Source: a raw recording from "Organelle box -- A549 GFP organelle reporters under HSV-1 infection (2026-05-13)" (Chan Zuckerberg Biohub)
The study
Live A549 human lung adenocarcinoma cells, each well carrying one GFP-tagged organelle marker, are filmed uninfected or with mCherry-tagged herpes simplex virus 1 (HSV-1) at MOI 3. For this marker the archive has 15 infected fields (well C3) and 9 uninfected fields (well D3). Fields of one well may overlap and are not independent replicates.

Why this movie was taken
It is one infected field (well C3) of that collection, made to follow organelles, cell shape, nuclei and virus signal together; it was not chosen for what it shows. Top left: GFP-COG8, a Golgi marker (maximum projection, which may not span the cells' whole depth). Top right: label-free phase, reconstructed from brightfield, one plane. Bottom left: the virus's mCherry, which fills infected cells, one plane. Bottom right: Hoechst (DNA), one plane. Spinning-disk confocal, 0.352 µm per pixel. Eight frames, at 0, 3, 6, 9, 12, 15, 18 and 21 h after virus was added; cells can move, divide or detach unseen between frames. Fixed contrast, fluorescence at gamma 0.7; the brightest parts can saturate. No correction for bleaching, drift or focus.

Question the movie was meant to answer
Do the COG8 signal, cell shape, nuclei and viral mCherry change over 21 h after virus addition, and if so when and in which cells?

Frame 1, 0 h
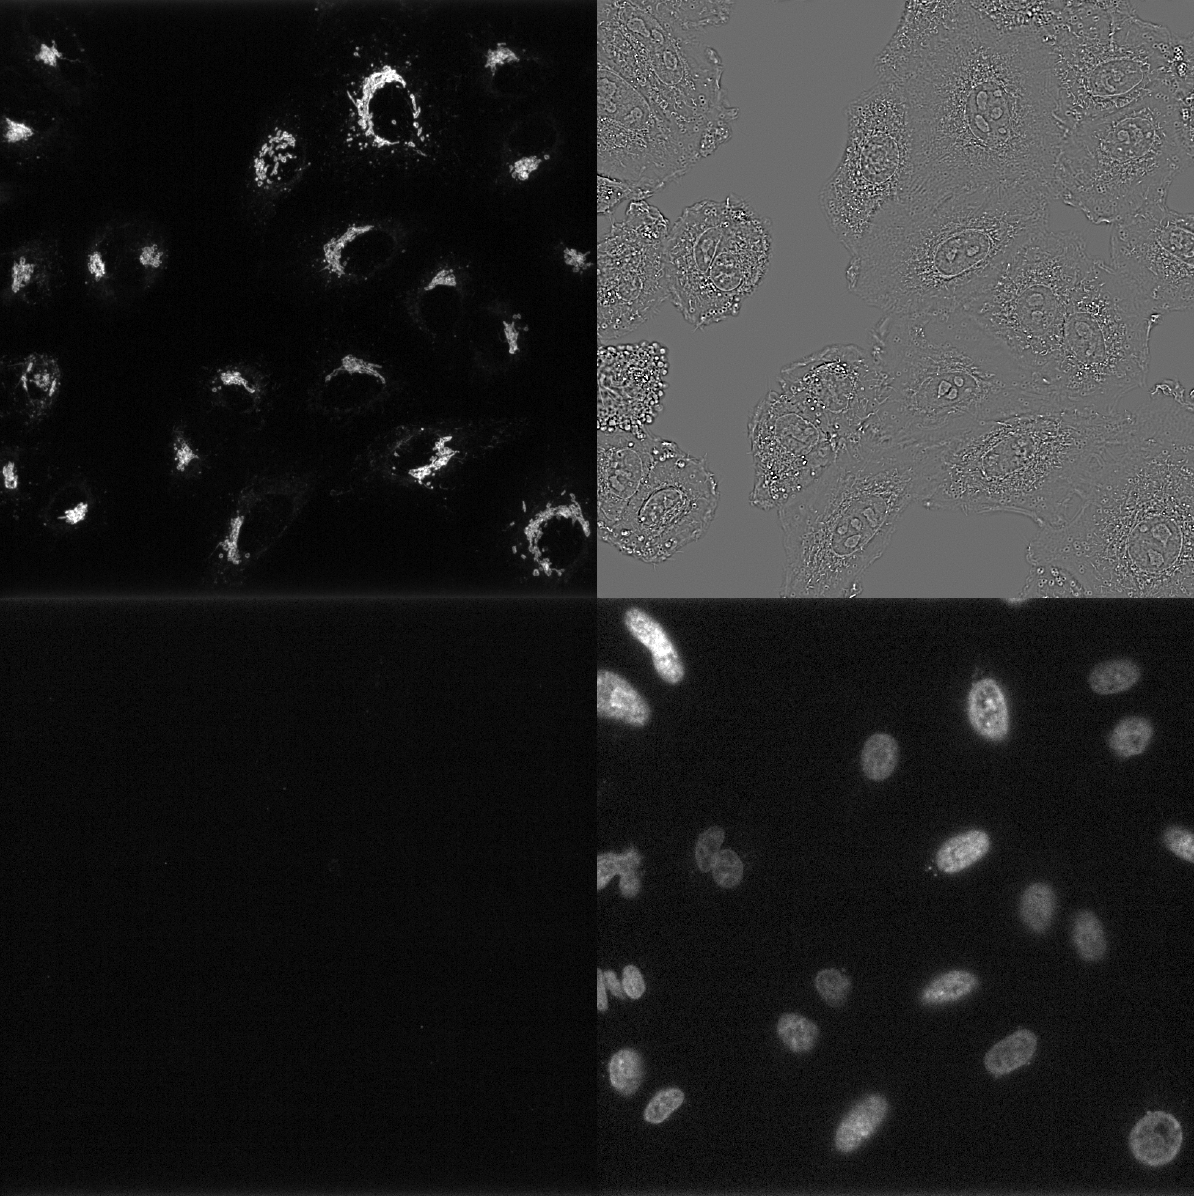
These A549 lung carcinoma cells are at the start of an HSV-1 infection, with their secretory machinery still organised. COG8 is a subunit of the COG complex, which tethers vesicles recycling within the Golgi and so keeps glycosylation enzymes in the right cisternae. Its GFP signal marks a compact Golgi beside the nucleus in most cells, and a longer ribbon curving around the nucleus in several large, spread cells. One rounded cell has paired nuclei or nuclear lobes with a Golgi patch on either side. Scattered COG8-positive fragments around some ribbons show that Golgi form varies before any viral effect.

The cells are mostly flat and adherent, with oval, Hoechst-stained interphase nuclei and clear nucleoli. A few at one edge have lobed or multiple nuclei, and one is densely granular, perhaps already stressed.

No cell is filled with mCherry, as expected before viral genes have had time to be expressed; this does not show which cells have received virus. From other work, HSV-1 replicates its DNA in the nucleus, and its capsids later acquire envelopes from trans-Golgi or endosomal membranes, often with Golgi dispersal. The experiment asks whether Golgi, nuclear and shape changes follow mCherry cell by cell.

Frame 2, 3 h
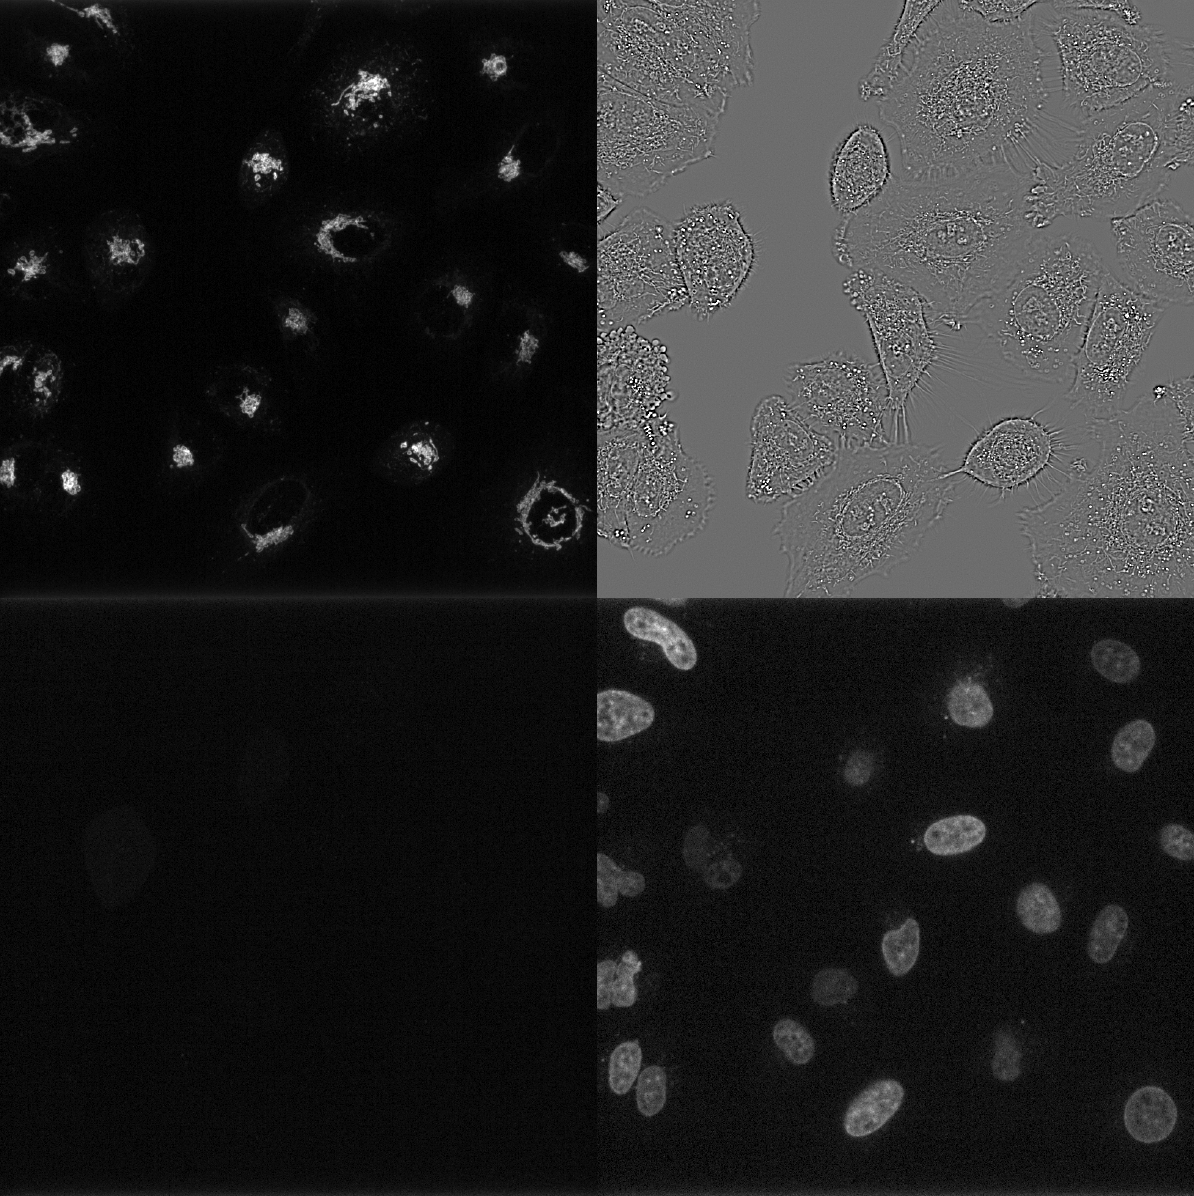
The first virus-driven expression is just becoming detectable: the cell with paired nuclei has filled faintly with mCherry, and a retracted cell above it is barely above background. In the paired-nuclei cell, the two COG8 patches have been replaced by one cluster between the nuclei, probably as Golgi stacks gathered toward a shared microtubule-organising centre.

Several cells have pulled in over these 3 h. Two are now compact, thick-edged bodies, and a third has narrowed, leaving retraction fibres where its margin withdrew. In them, the Golgi has drawn into a tighter juxtanuclear mass. The large upper cell has also lost its perinuclear ring for a cluster, yet remains spread, while the large lower-right cell keeps its ring. The Golgi is thus compacting rather than dispersing.

Most of these cells lack visible mCherry, so this could be early infection before reporter accumulation, or stress and ordinary motility. Their dimmer Hoechst probably reflects nuclei lifted from the single focal plane, not DNA loss.

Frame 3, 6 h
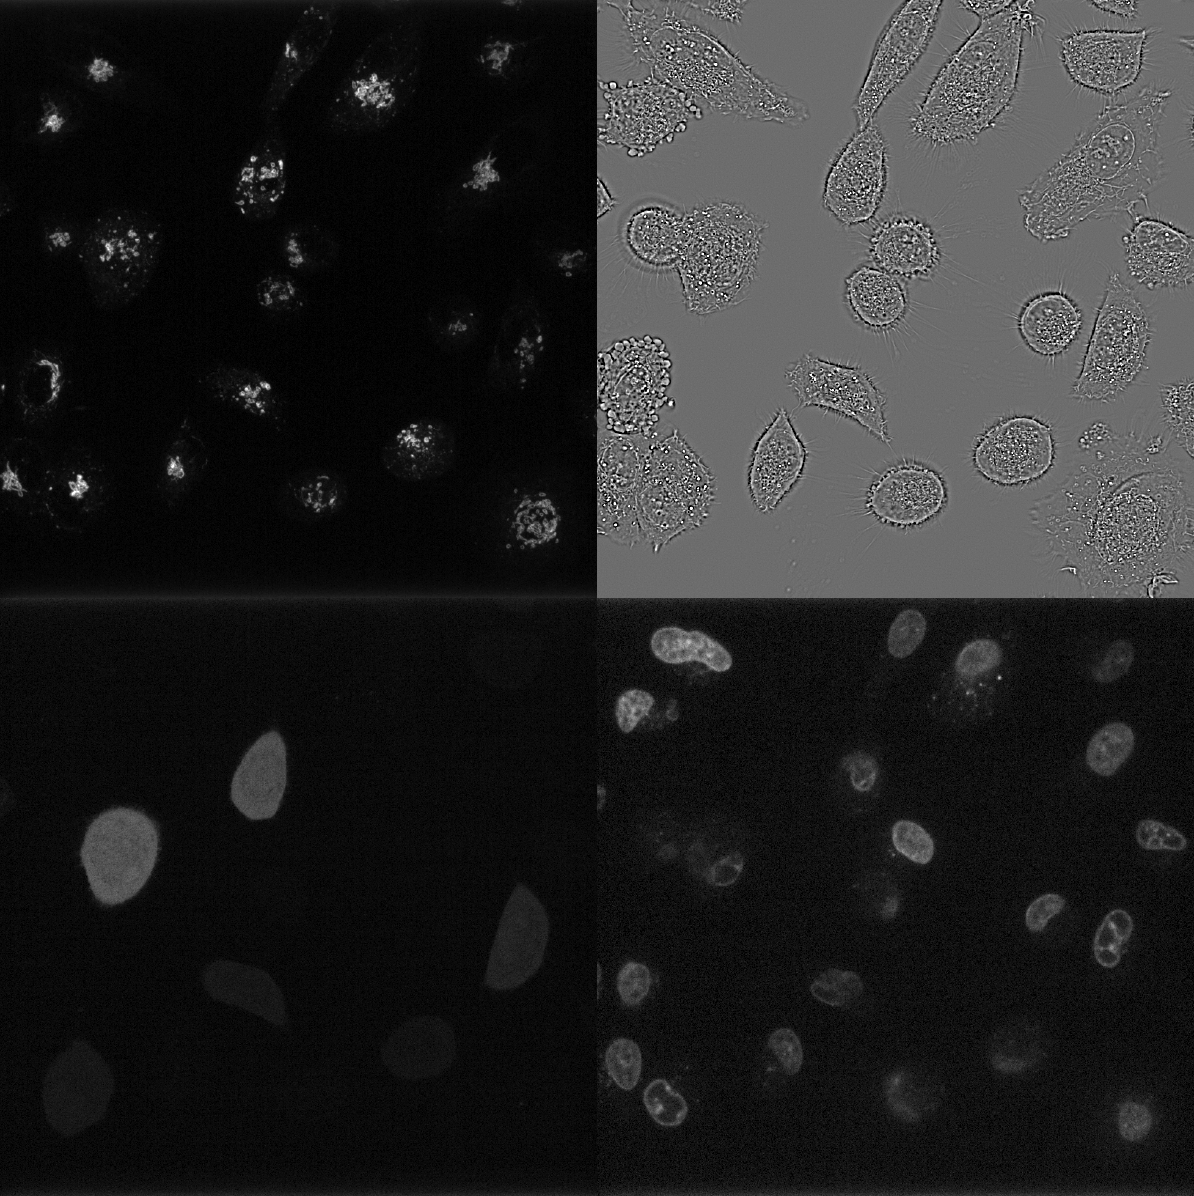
Viral gene expression has now taken hold in some cells, and their nuclei are being reorganised. mCherry has risen strongly in the paired-nuclei cell and its neighbour above, is intermediate in a cell on the right, and is faint in three more. In several of these, Hoechst now outlines the nuclear rim and strands around dark interiors, probably because growing viral replication compartments displace host chromatin. One nucleus at the right edge has similar dark spaces while its mCherry is barely above background, so the reporter can be very weak when nuclear change is already plain.

The Golgi is breaking up in the three brightest cells: COG8 clusters have become scattered puncta. A faintly positive cell at lower left still has a compact Golgi despite its cleared nucleus, so dispersal is not strictly tied to chromatin change. In the large lower-right cell, without mCherry, the COG8 ring has only drawn in to a tight nest of curls, its radius falling by about a third. Compaction thus continues there while other Golgi disperse, fitting reports that the Golgi compacts before it fragments (PMC7948757).

Many cells have rounded, including several with mCherry at or barely above background, and cells now cover about 55% of the field instead of about 73% at 3 h. Early infection, or stress, could explain this.

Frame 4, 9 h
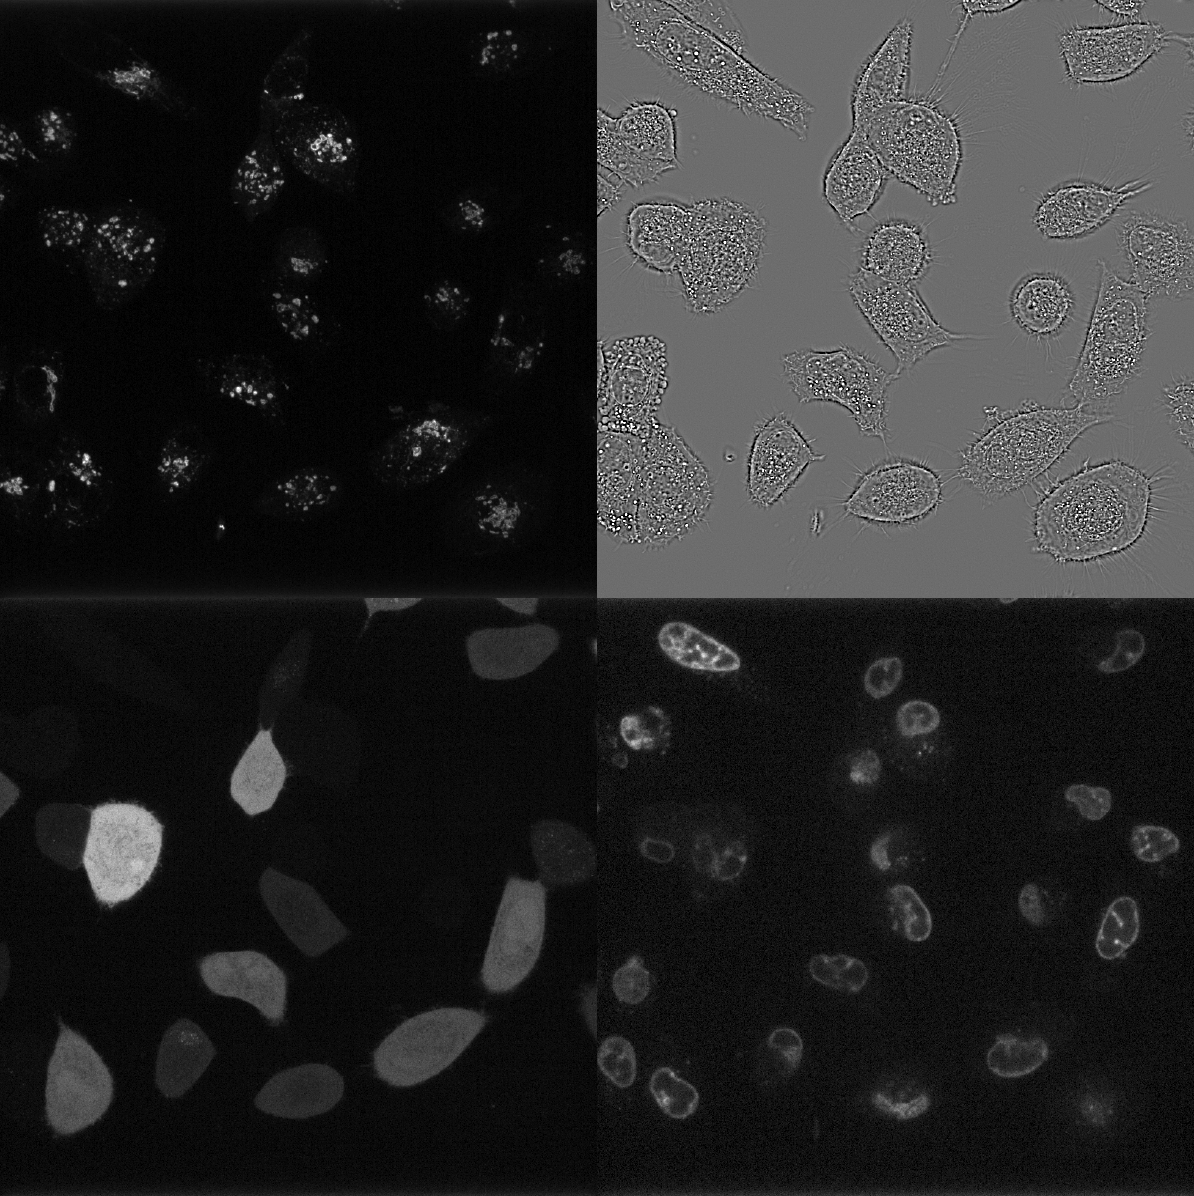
Infection is now well advanced across most of the field, but cells remain out of step. mCherry has strengthened in every cell positive at 6 h and appeared in several others. The right-edge cell, whose mCherry was barely detectable when its nucleus first cleared, is now plainly positive. The large upper-left nucleus also has Hoechst broken by dark spaces while mCherry is barely detectable, so nuclear change and first reporter signal arise within one 3 h step. More nuclei show marginal DNA and internal strands, consistent with expanding replication compartments.

The Golgi has fragmented more widely: the lower-left cell's compact COG8 patch is now separate puncta, as in most mCherry-positive cells. The granular left-edge cell without visible mCherry keeps a curved ribbon, and the large lower-right cell, also without it, keeps its COG8 in one tight nest as it retracts its thin margins. Golgi breakup is thus so far concentrated in cells expressing the reporter.

The first mCherry puncta have appeared, as small clusters over the nuclei of the spindle-shaped and triangular cells and more scattered in the right-edge cell. Their nuclear position suggests reporter gathered at replication sites, or aggregates.

Two rounded cells have spread or elongated again while gaining mCherry, so they can still remodel their cytoskeleton, although the field as a whole is no better covered than at 6 h.

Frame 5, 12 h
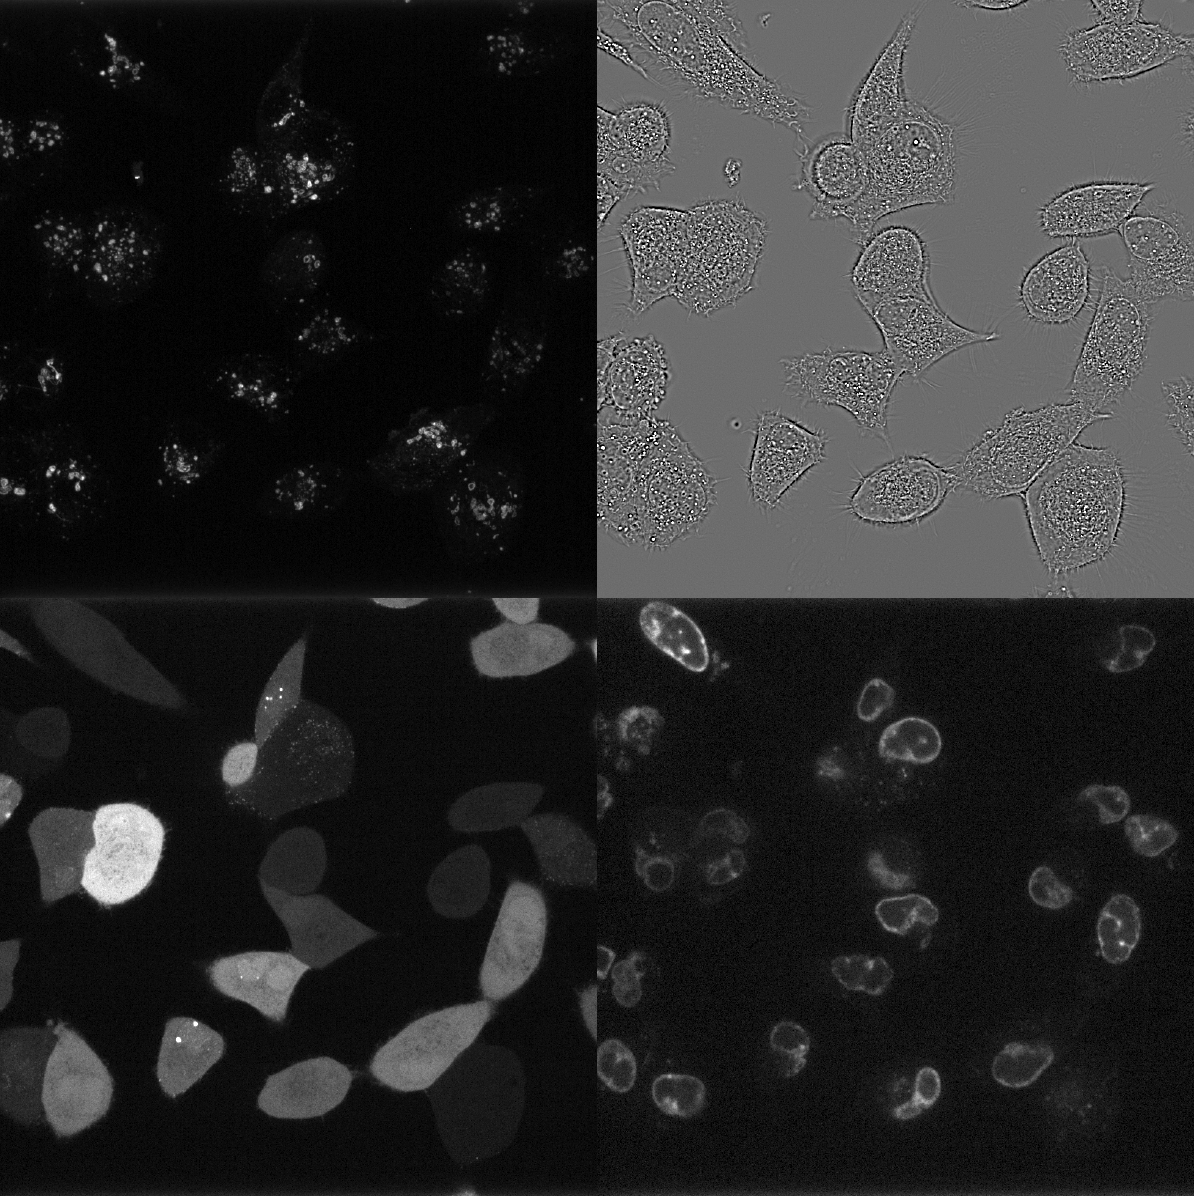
Viral expression has now reached nearly every cell, so the spread in timing looks more like delay than escape. With a similar mCherry-expressing virus, onset varied by more than 3 h between cells even at MOI 5 (PMC5671993). The large lower-right cell, whose Golgi drew in by 6 h without mCherry, is now faintly positive, so that compaction may have been an early step of infection. Its COG8 nest is opening into curved and ring-like pieces, perhaps swollen or curled cisternae. The large upper-left cell has also brightened. The granular left-edge cell still lacks clear mCherry, yet its ribbon has collapsed into a short clump, so stress remains possible there.

Marginal Hoechst and dark interiors are clearer in several nuclei, including that of the large upper cell, consistent with replication compartments continuing to expand.

The fine mCherry clusters of the spindle-shaped and triangular cells have been replaced by a few large bright spots, as if small assemblies had merged, and many fine puncta have appeared in the large upper cell, over its nucleus and along its outer margin. These could be reporter aggregates, lysosomal accumulation or uptake from neighbours; they cannot be called virions.

One strongly positive cell has rounded against that upper cell, while other cells have spread, so shape still does not track mCherry level.

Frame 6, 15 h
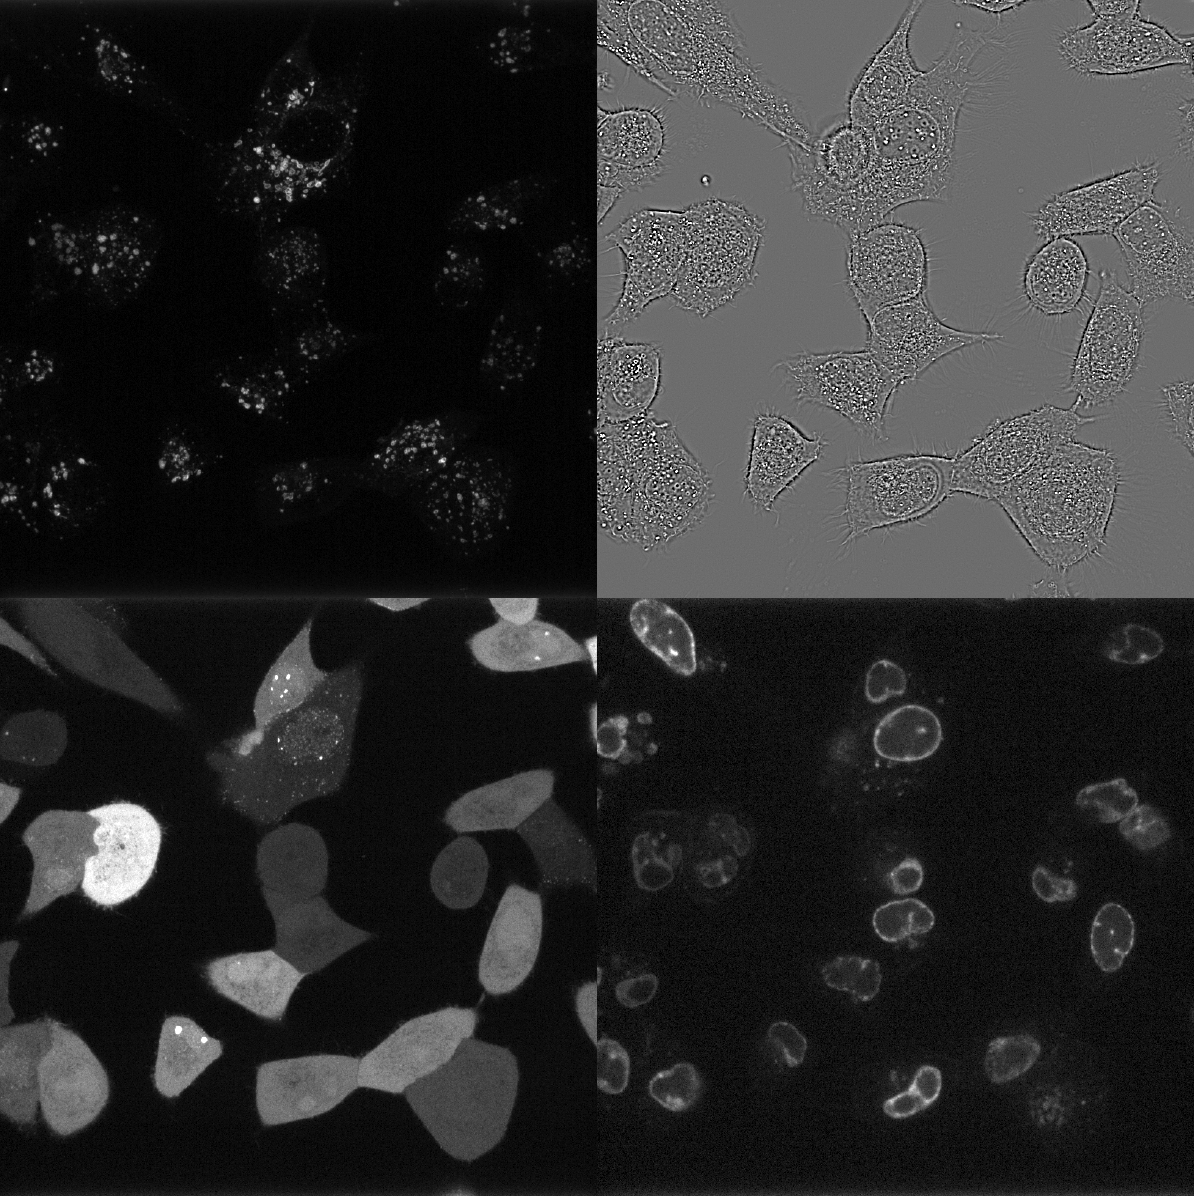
Late infection is now reshaping the last large organised cells. The big lower-right cell has moved from faint to intermediate mCherry as its curved COG8 pieces broke into finer puncta spread across the cell, so Golgi dispersal progresses with viral expression there. The granular left-edge cell has changed as a whole: its COG8 clump has become puncta, the blebs along its margin have gone, and its nucleus has turned from evenly stained to a Hoechst rim around a dark interior. That is the nuclear change seen in the infected cells, so infection now probably explains its Golgi breakup even though mCherry is at the limit of detection.

In the large upper cell, mCherry puncta are now conspicuous over the cleared nucleus and along its rim, and the spots in its spindle-shaped neighbour have enlarged, also overlying the nucleus. This makes lysosomes or uptake less likely for those spots; nuclear reporter assemblies are possible.

The rounded cell beside them has lost most of its in-plane mCherry but keeps its round outline. The spreading upper cell may have lifted it out of focus, or it may have leaked.

Near the left edge, one nucleus is surrounded by round Hoechst-positive bodies. That nucleus was single and unlobed early on and the first bodies lay beside it by 6 to 9 h, which favours fragmentation or budding over pre-existing lobes. A lower cell has flattened again, so adhesion persists.

